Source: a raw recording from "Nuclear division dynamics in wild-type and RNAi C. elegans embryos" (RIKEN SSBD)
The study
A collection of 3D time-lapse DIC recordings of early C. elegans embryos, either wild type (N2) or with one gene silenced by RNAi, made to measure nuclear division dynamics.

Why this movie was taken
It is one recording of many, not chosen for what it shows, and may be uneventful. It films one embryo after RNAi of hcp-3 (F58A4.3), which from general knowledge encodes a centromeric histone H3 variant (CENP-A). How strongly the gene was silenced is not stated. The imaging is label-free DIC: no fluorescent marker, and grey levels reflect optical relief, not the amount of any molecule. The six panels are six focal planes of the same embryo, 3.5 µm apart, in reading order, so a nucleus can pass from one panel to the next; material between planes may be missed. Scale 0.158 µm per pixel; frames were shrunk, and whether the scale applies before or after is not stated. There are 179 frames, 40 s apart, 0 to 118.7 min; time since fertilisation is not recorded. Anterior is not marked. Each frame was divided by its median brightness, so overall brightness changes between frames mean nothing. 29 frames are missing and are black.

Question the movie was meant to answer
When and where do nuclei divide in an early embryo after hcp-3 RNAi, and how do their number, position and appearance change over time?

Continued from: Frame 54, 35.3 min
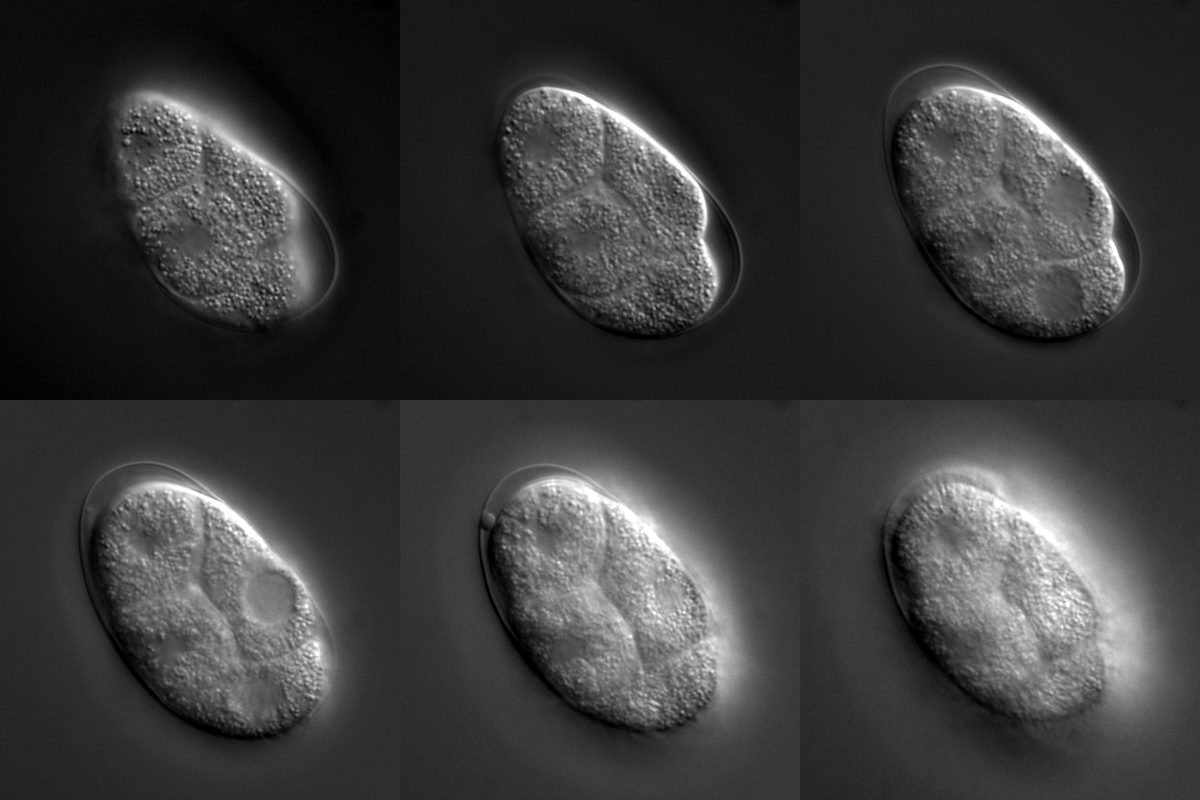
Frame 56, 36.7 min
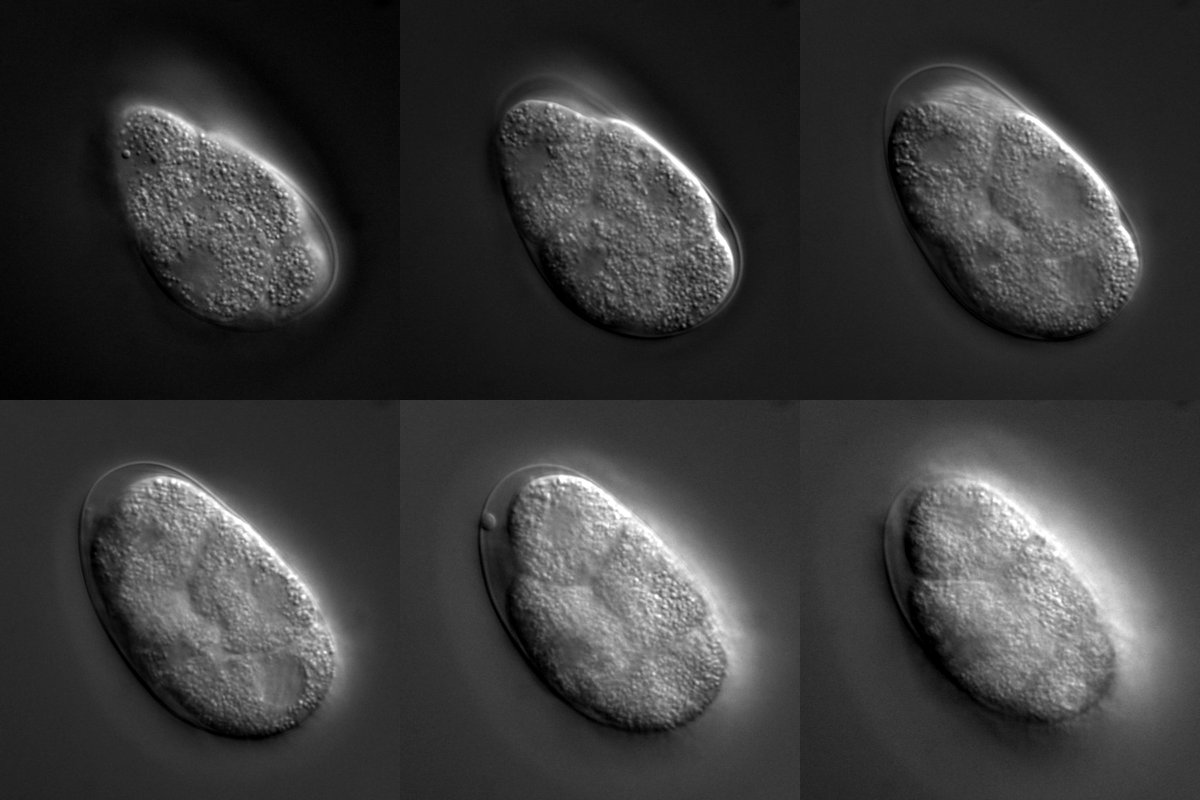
EMS has now entered mitosis, roughly 2 min after the AB daughters, while P2 still lags. The sharp outline of EMS's nucleus has given way to a diffuse granule-poor zone in the third and fourth planes, consistent with nuclear envelope breakdown. P2's nucleus remains large and outlined, but now lies close to the EMS boundary and is clearest one plane deeper.

ABa and ABp are probably completing cleavage through the depth of the embryo. Their shallow and deep portions have slid apart: the deep part of ABa has drawn away from the dorsal eggshell toward the ventral side, while its shallow part stays dorsal. A crisp ABa–ABp boundary has appeared in the deepest planes. In wild-type embryos these spindles skew, driven partly by chiral cortical flow, to establish left-right asymmetry; handedness cannot be assigned here.

The elongating cells probably push P2 into the posterior eggshell space, which has nearly closed in the middle planes. AB descendants show only fuzzy smooth patches, so segregation is still unresolved.

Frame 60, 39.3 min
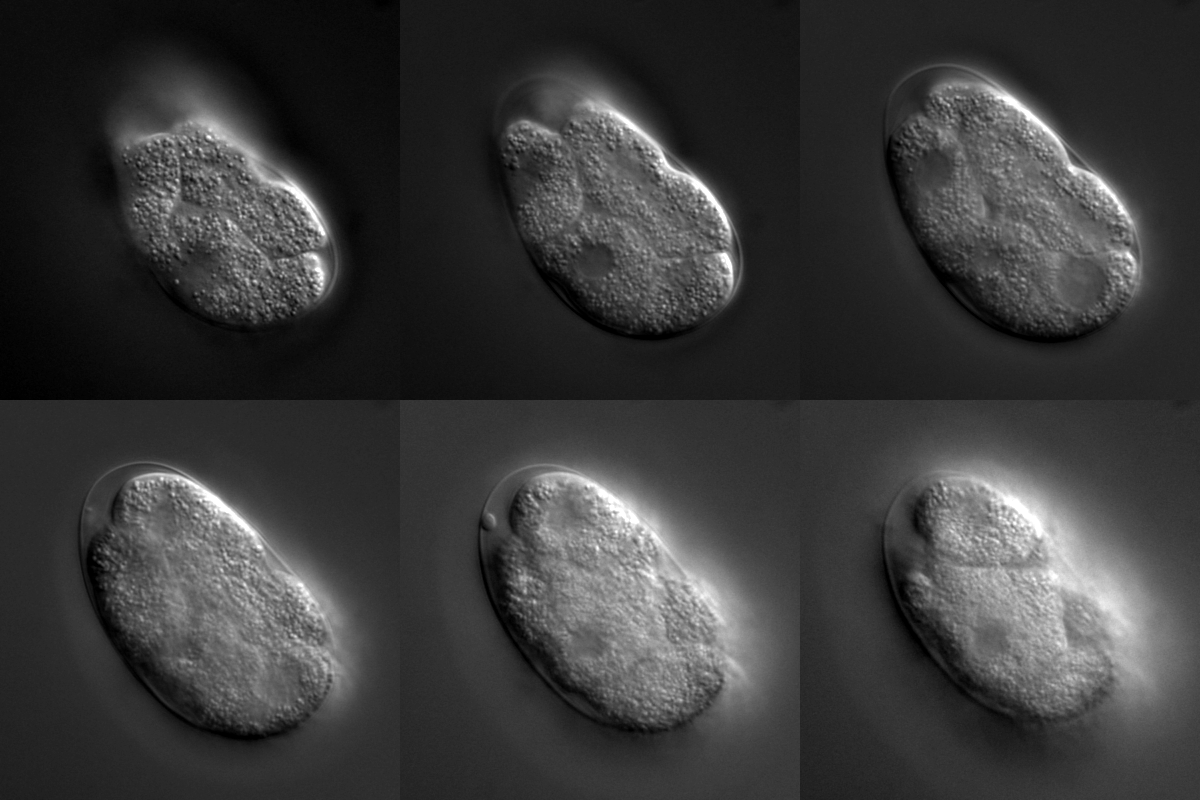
EMS is now dividing along the embryo's long axis while P2 still waits, so the lineage order persists. EMS lengthened from about 38.0 min, driving its posterior end toward the eggshell and carving a deepening cleft against P2. By 39.3 min its ventral surface also indents, probably the start of the MS–E furrow, but no membrane crosses it yet. In wild-type embryos, Wnt and Src signals from P2 orient this spindle, so that response appears intact. P2's nucleus remains round and sharply outlined.

The AB daughters' inferred cleavage is now supported: ABp's shallow and deep descendants each have a rounded, granule-free nucleus, and ABa's shallow descendant has one too. ABa's deep descendant shows only a fuzzy patch. It occupies the anterior tip, while its shallow sister has withdrawn backward beside the lengthening EMS, preserving the skew.

I see no convincing repeat of ABa's paired compartments, though small chromatin fragments or unequal chromosome sets could escape DIC.

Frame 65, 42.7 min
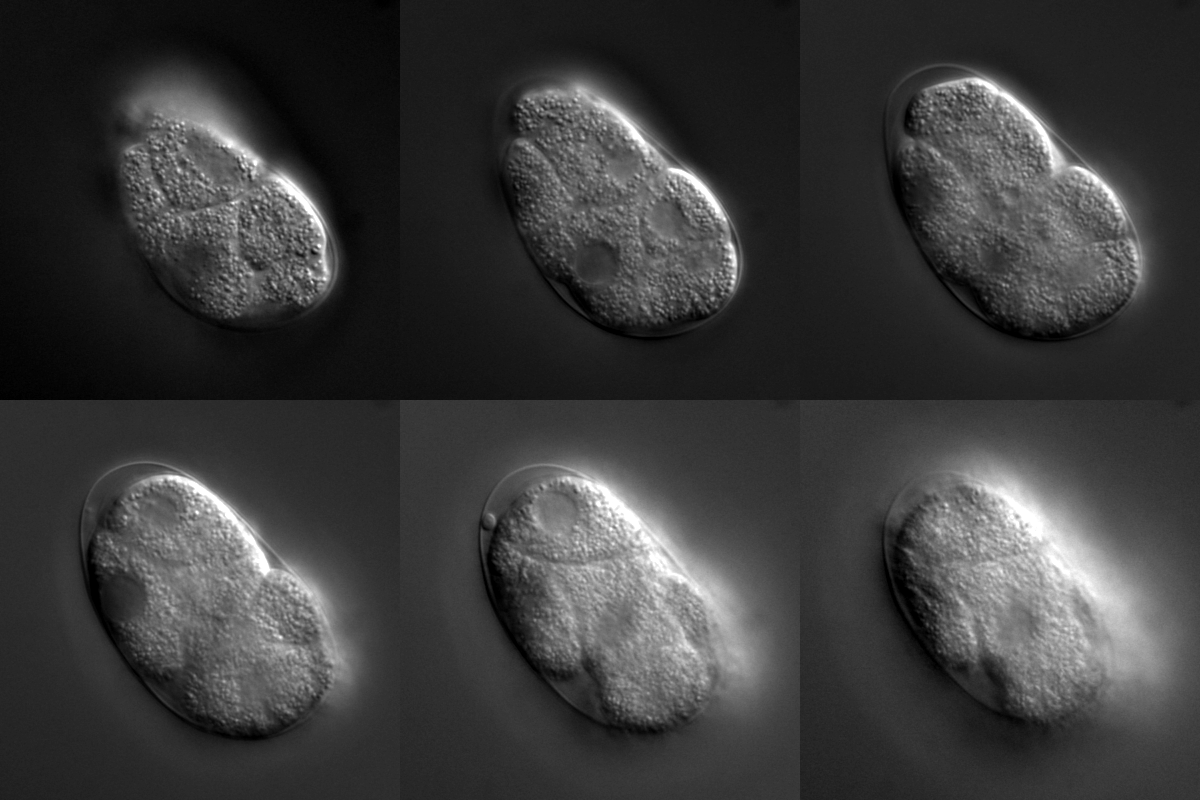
EMS has divided into MS and E, giving a seven-cell embryo. The ventral notch deepened within 40 s, and a boundary separated the daughters in the shallow planes by 40.7–41.3 min. Each now has a single smooth, granule-free nucleus, E's outlined more sharply than MS's. The nucleus of ABa's deep daughter, only a fuzzy patch before, also became round and sharp, so all four AB granddaughters have re-formed nuclei. ABa's paired compartments have not visibly recurred, though unequal chromosome sets remain possible.

P2 has probably entered mitosis last: its nuclear outline faded from 40.0 min to a diffuse granule-poor zone, consistent with envelope breakdown, without a furrow yet.

Between 41.3 and 42.7 min, some cells shifted relative to their neighbours. ABa's shallow daughter sank one plane along the dorsal side, ABp's deep daughter moved ventrally, and MS and E spread into shallower planes over P2. Meanwhile the nuclei of ABa's deep daughter and ABp's shallow daughter kept their depth and position, so the cell mass did not simply roll as one body inside the eggshell. The cells are probably sliding past one another, perhaps making room for P2 as it lengthens.

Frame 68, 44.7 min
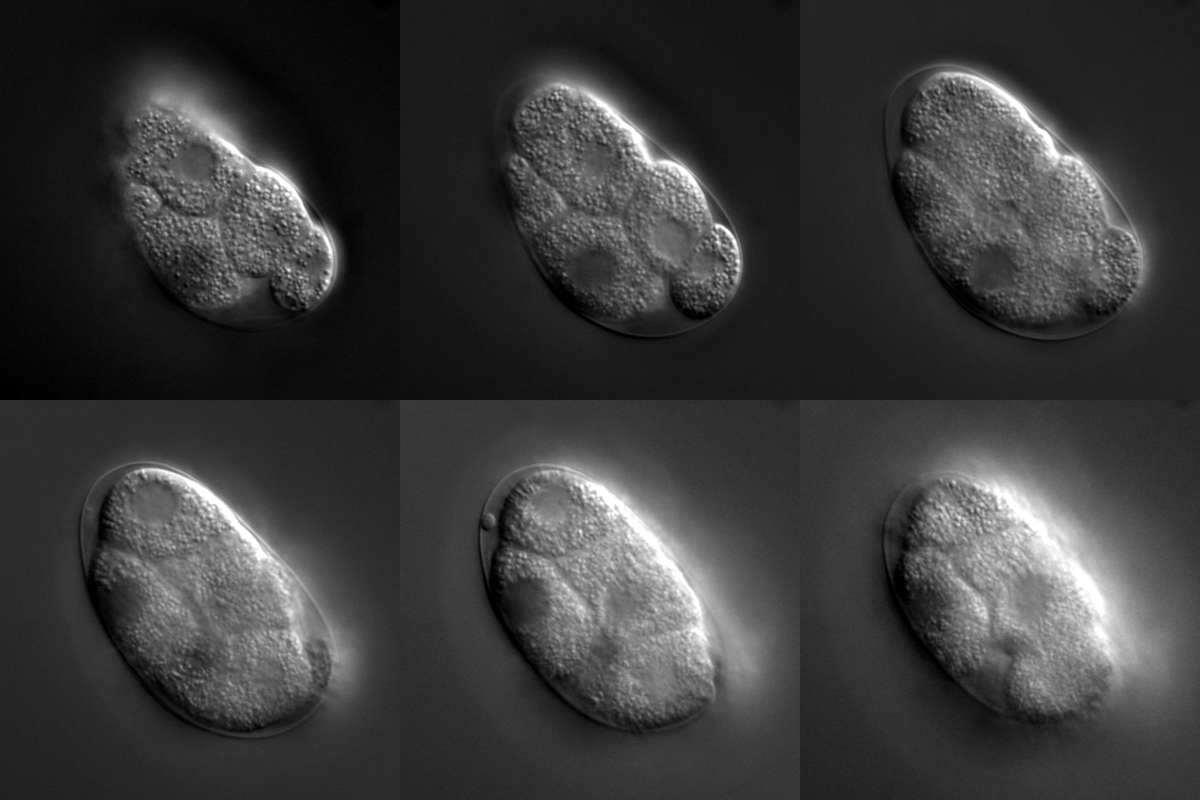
P2 has cleaved into a small P3 and a larger C, probably bringing the embryo to eight cells. By 43.3 min a lobe was separating at the posterior-ventral end in the shallow planes. Within the next 40–80 s it rounded into a distinct small cell beside E, while its much larger sister fills the posterior end in the deeper planes. P3 thus buds off about 3 min after the MS–E cleavage, so P-lineage size asymmetry and last-place timing persist. In wild-type embryos, cortical polarity and signalling between P2 and EMS place P3 next to E, which this arrangement fits.

P2's elongation across the depth of the embryo may have contributed to the cell shifts seen before 42.7 min.

The AB granddaughters, MS and E keep single, granule-free nuclei, E's now especially crisp. C and P3 show only vague smooth patches, so their nuclear re-formation, and whether they inherited complete chromosome sets, remains unresolved.

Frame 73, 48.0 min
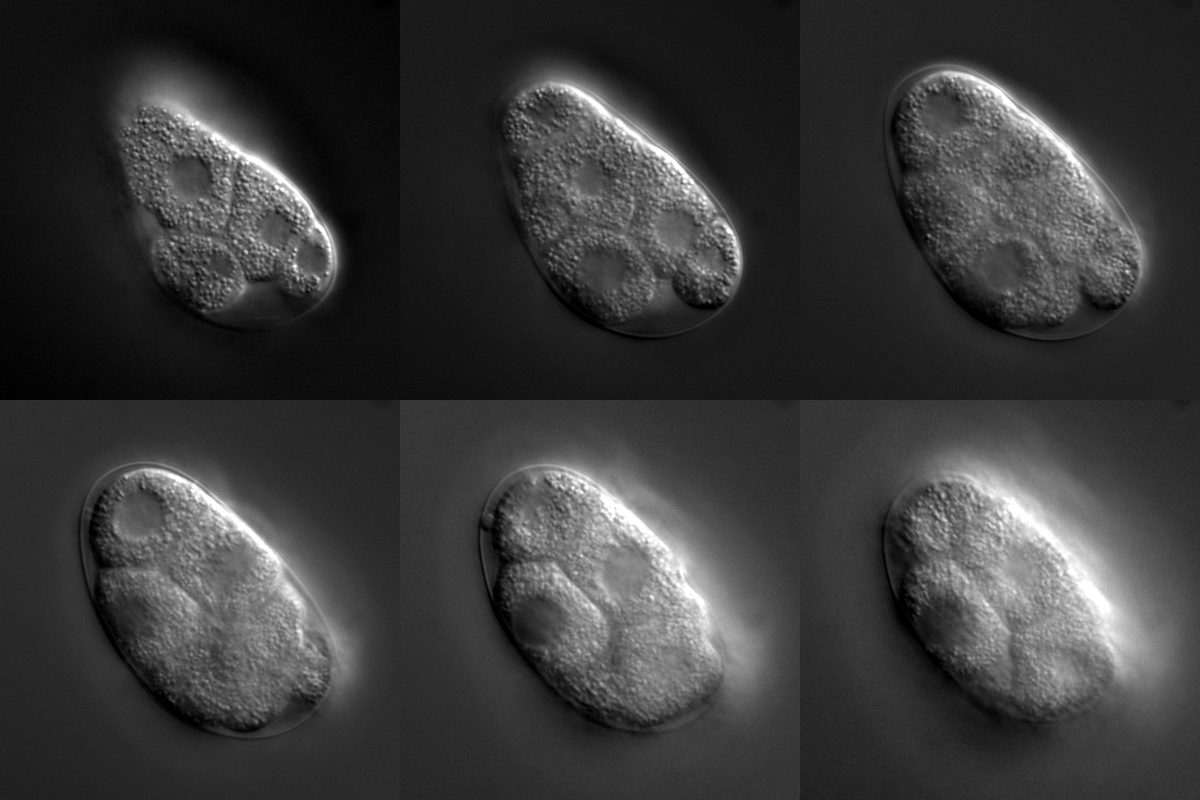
P3 has rebuilt its nucleus after the P2 division. A faint smooth patch in P3 at 45.3 min expanded and became a sharply bounded, single nucleus by 47.3 min, filling much of this small cell. C shows at most a diffuse smooth zone in the deepest plane; its nucleus may lie out of focus, so I cannot call this a segregation defect.

No cell has visibly divided since 44.7 min. The AB granddaughters are still undivided, but the large nuclei and convex outlines of ABp's shallow daughter and the dorsal ABa daughter suggest that the AB lineage is approaching its next mitosis. No nuclear envelope breakdown is evident.

The MS–E cleft on the ventral surface flattened by about 47.3 min, consistent with cortical relaxation and adhesion after cleavage. ABa's deep daughter spread into the anterior eggshell space and its nucleus rose to shallower planes, as did E's, while the dorsal ABa daughter largely left the shallow planes. Cell rearrangement, with or without rolling, therefore continues.

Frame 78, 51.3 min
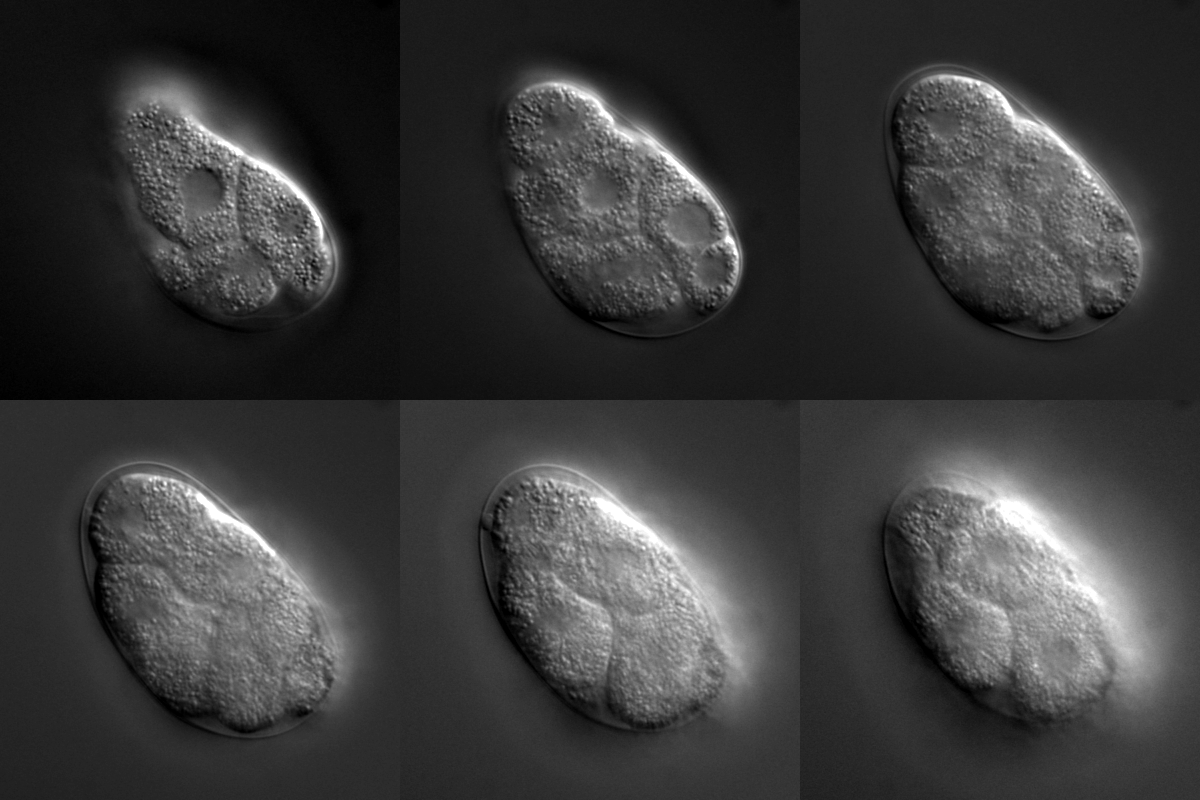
All four AB granddaughters have probably entered mitosis within about 2 min of one another, about 15 min after their mothers did. The nuclei of ABa's dorsal daughter and ABp's deep daughter became diffuse, granule-poor zones by 49.3 min. That of ABp's shallow daughter spread and blurred by 50.0 min, and that of the anterior ABa daughter followed by 50.7–51.3 min, consistent with nuclear envelope breakdown.

The cells also change shape. ABa's dorsal daughter bulges into its neighbours, and a ventral notch deepens behind the anterior cell, which suits mitotic rounding. ABp's shallow daughter lengthens into the posterior space toward P3, probably as its spindle elongates. I see no completed cleavage.

MS, E and P3 keep outlined nuclei, so the AB lineage still leads. C now shows a rounded smooth area in the deepest plane, probably its re-formed nucleus, which supports focal depth over failed segregation. Chromosome content remains hidden; the AB daughters' nuclei will be the next test.

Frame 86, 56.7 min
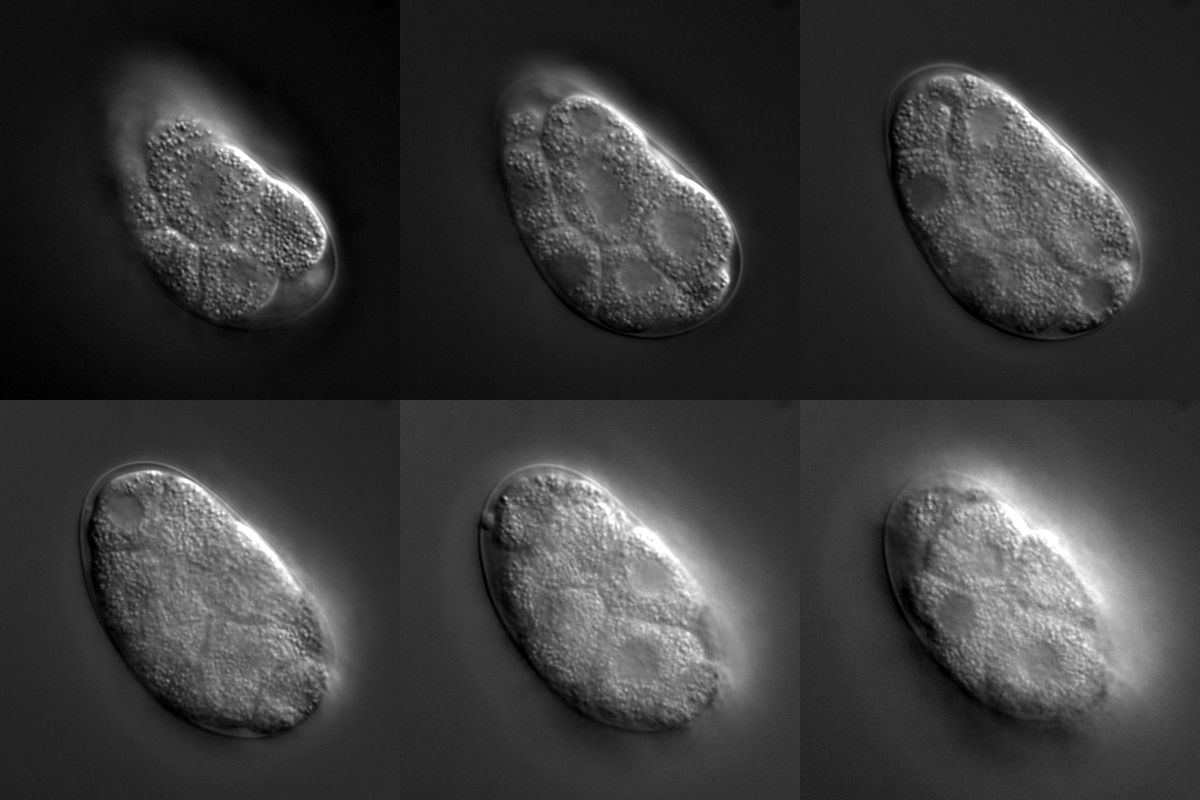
The AB lineage is completing its third round of division, probably bringing the embryo to about 12 cells: eight AB descendants plus MS, E, C and P3. From 52.0 to 54.7 min, furrows cut the AB granddaughters almost together. A membrane splits the anterior ABa daughter, and another divides ABp's shallow daughter into two neighbours. Deeper clefts opened and then flattened by 56.0 min, as rounded cells relaxed and re-adhered.

At least seven single, granule-free nuclei can be placed among the AB descendants; the eighth may lie between or beyond the planes. I see no clear repeat of ABa's earlier paired compartments, arguing against severe nuclear fragmentation, but not against unequal chromosome inheritance.

MS's nucleus, sharp at 51.3 min, became larger and diffuse by 56.0–56.7 min, consistent with mitotic entry and envelope breakdown. E's nucleus is softening but remains recognisable, so it probably follows. C and P3 keep outlined nuclei. P3 has left the shallow planes and sits deeper, probably displaced as its neighbours divided and E bulged posteriorly.

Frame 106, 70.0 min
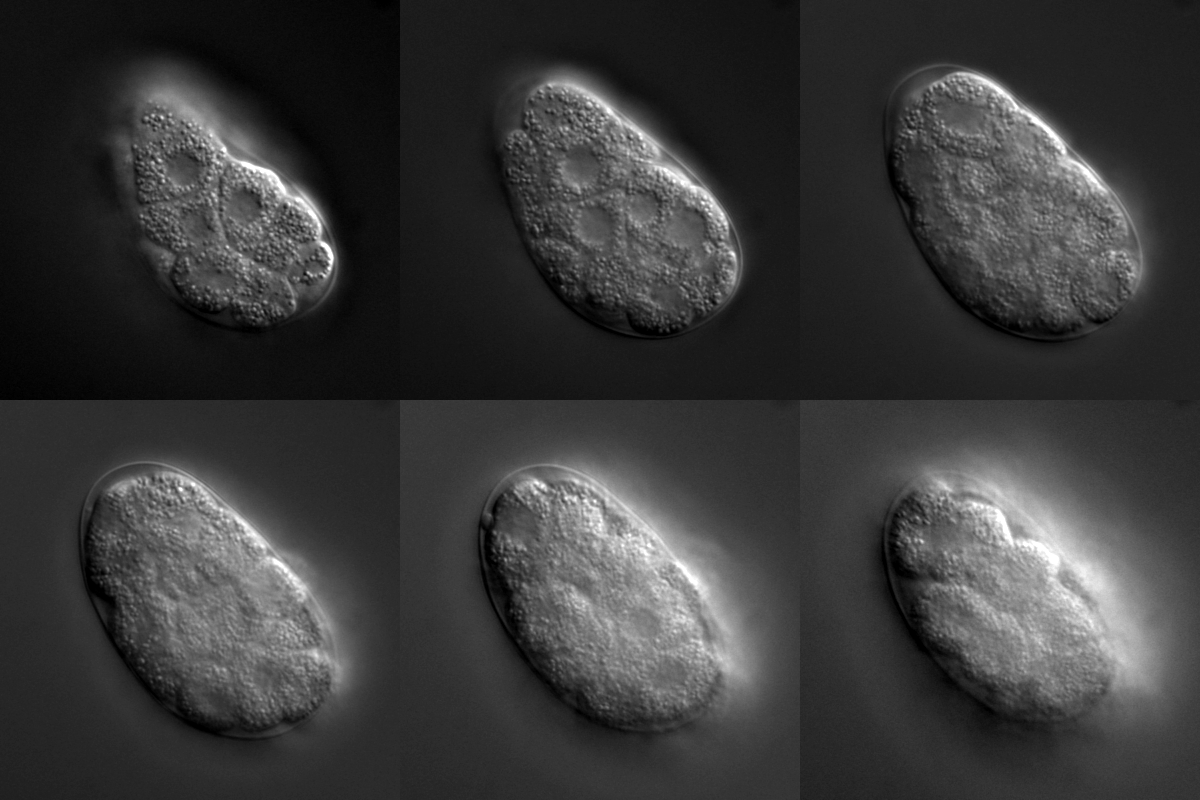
MS, E and probably C have divided, and most AB descendants now appear to be entering their next mitosis, so the lineages still cycle in waves. MS lengthened and indented at 58.0 min and was cut in two by 59.3–60.0 min. E followed within about a minute: its nuclear outline faded at 58.0 min, it notched at 59.3 min, and a boundary separated its daughters by 60.0–60.7 min. All four daughters had re-formed nuclei by 62–65 min; these are the four nuclei now clear in the shallow ventral cells. C's deep territory lengthened at 61.4–62.0 min and was cleft by 63.4–65.4 min, although the cleavage is hard to trace across planes.

The AB nuclei, sharp at 65.4 min, have largely blurred by 70.0 min, most clearly in ABp's shallow daughters and the deep cells. These cells also bulge and notch the surface, as expected with envelope breakdown and rounding, about 15 min after their last cleavage. P3 had an outlined nucleus at 65.4 min that was diffuse by 69.3 min; by 70.0 min a small rounded body protrudes at the posterior tip in the shallowest plane while a second rounded cell lies deeper, so P3 is probably dividing.

Repeated single nuclei and orderly timing make strong CENP-A depletion less likely, though subtle missegregation remains possible.

